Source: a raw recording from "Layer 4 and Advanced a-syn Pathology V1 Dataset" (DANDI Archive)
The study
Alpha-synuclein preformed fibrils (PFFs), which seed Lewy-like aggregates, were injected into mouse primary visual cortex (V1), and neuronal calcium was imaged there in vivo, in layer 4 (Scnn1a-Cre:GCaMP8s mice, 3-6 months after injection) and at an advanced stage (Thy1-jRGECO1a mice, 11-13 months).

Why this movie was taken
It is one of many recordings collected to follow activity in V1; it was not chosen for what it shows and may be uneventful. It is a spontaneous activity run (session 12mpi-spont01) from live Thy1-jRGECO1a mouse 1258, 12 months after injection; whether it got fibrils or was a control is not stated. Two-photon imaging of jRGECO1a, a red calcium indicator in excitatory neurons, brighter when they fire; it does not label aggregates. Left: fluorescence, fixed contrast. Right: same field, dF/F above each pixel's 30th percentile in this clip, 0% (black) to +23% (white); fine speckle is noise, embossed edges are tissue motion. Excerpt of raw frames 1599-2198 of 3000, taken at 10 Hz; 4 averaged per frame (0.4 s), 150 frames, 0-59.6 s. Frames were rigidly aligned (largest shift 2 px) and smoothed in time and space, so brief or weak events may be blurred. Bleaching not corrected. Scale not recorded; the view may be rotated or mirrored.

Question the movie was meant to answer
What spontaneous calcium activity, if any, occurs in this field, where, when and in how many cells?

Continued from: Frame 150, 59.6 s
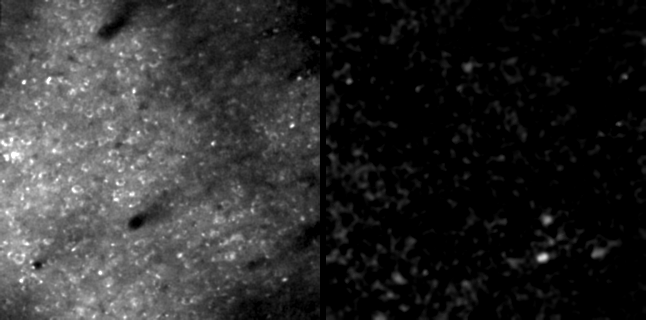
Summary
Excitatory neurons in this patch of visual cortex fire sparsely and in relay. Spiking admits calcium, jRGECO1a brightens in the soma, and the signal usually falls within about a second, the shortest these averaged frames can show. Without a stimulus, recurrent input and behavioural state probably set who fires.

Four strongly lit cells overlap at 0.8 s. Separated neurons then take turns, including two large, lasting signals around 6.8 s, two at 15.2 s and a strong burst at 25.6-26.4 s between the elongated and larger round vessels. Near-silent spells fall around 27.6, 36.8-38.4, 44.8 and 54.8 s. Beyond the larger round vessel, neighbours fire together or in succession at 22.4-23.6, 31.6-34.0, 46.0-47.6 and 56.0-59.6 s.

The mesh of dendrites and axons also rises and falls, almost field-wide at 43.6-44.0 and 46.8-47.2 s (by about 8.5% at its peak), and in seesaws across the field at 23.6 and 48.0 s. Rings and puncta keep their focus and position through these swings, unlike in the axial shift at 4.4-6.0 s. Shared input is therefore a likelier source than tilt or refocusing.

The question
The movie answers this largely. Spontaneous activity is present: brief, mostly asynchronous calcium rises in scattered somata on both sides of the vessels. Leaving out the frames with focus shifts, about 120 events at about 75 sites stood at least 8% above their surroundings. Typically one to five were lit at once, up to 12 at 0.8 s; the same test found only two downward events. A lower cut-off of 6% gives about 250 events at about 135 sites, so the number depends on the threshold, and sites are not proven single cells.

The best evidence is at 0.8-1.6, 15.2, 25.6-26.4, 47.6-48.4 and 58.8-59.6 s, and in sites that light repeatedly. The spots at 4.4 and 13.6 s are insecure because of focus shifts. The line at 22.4-23.6 s is probably real. I saw no convincing synchronous burst of somata. Weak or very brief events may be missed, and treatment effects cannot be judged.

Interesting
1. Neighbours beyond the larger round vessel repeatedly fire close in time. This could reflect a locally connected ensemble or shared input. The region holds about 30% of the weaker and stronger events in about 21% of the area, but nearby sites are not co-active clearly beyond time-shuffled chance, so my confidence is low. Segment the somata across all 3000 frames and compare pairwise correlation against distance with shuffled data.

2. The mesh brightens broadly without a matching burst of somata, as at 44.0 s, and more sites tend to be lit when it is high. This could be shared input carried by active dendrites and axons, or out-of-focus activity. In mouse visual cortex, stimulus-independent neuropil signals are coherent over at least 200 µm (PMC5519560). Bright puncta rise less than the mesh around them, as expected of lysosomal indicator, which responds less to calcium (PMC4846379). I am moderately sure that this is calcium. A calcium-insensitive reference fluorophore, plus pupil and running records, would test it.

3. Some cells hold their signal for longer than a second, such as the one at 25.6-26.4 s and the one beside the smallest vessel that stays raised or refires from about 5 to 16 s. Because the indicator's half-decay in such mice is 110-180 ms (PMC6181368), prolonged or repeated spiking is likelier than slow indicator decay, though slow calcium clearance is possible. Targeted electrical recording would tell them apart; comparing fibril-injected and control mice would test any link to pathology.

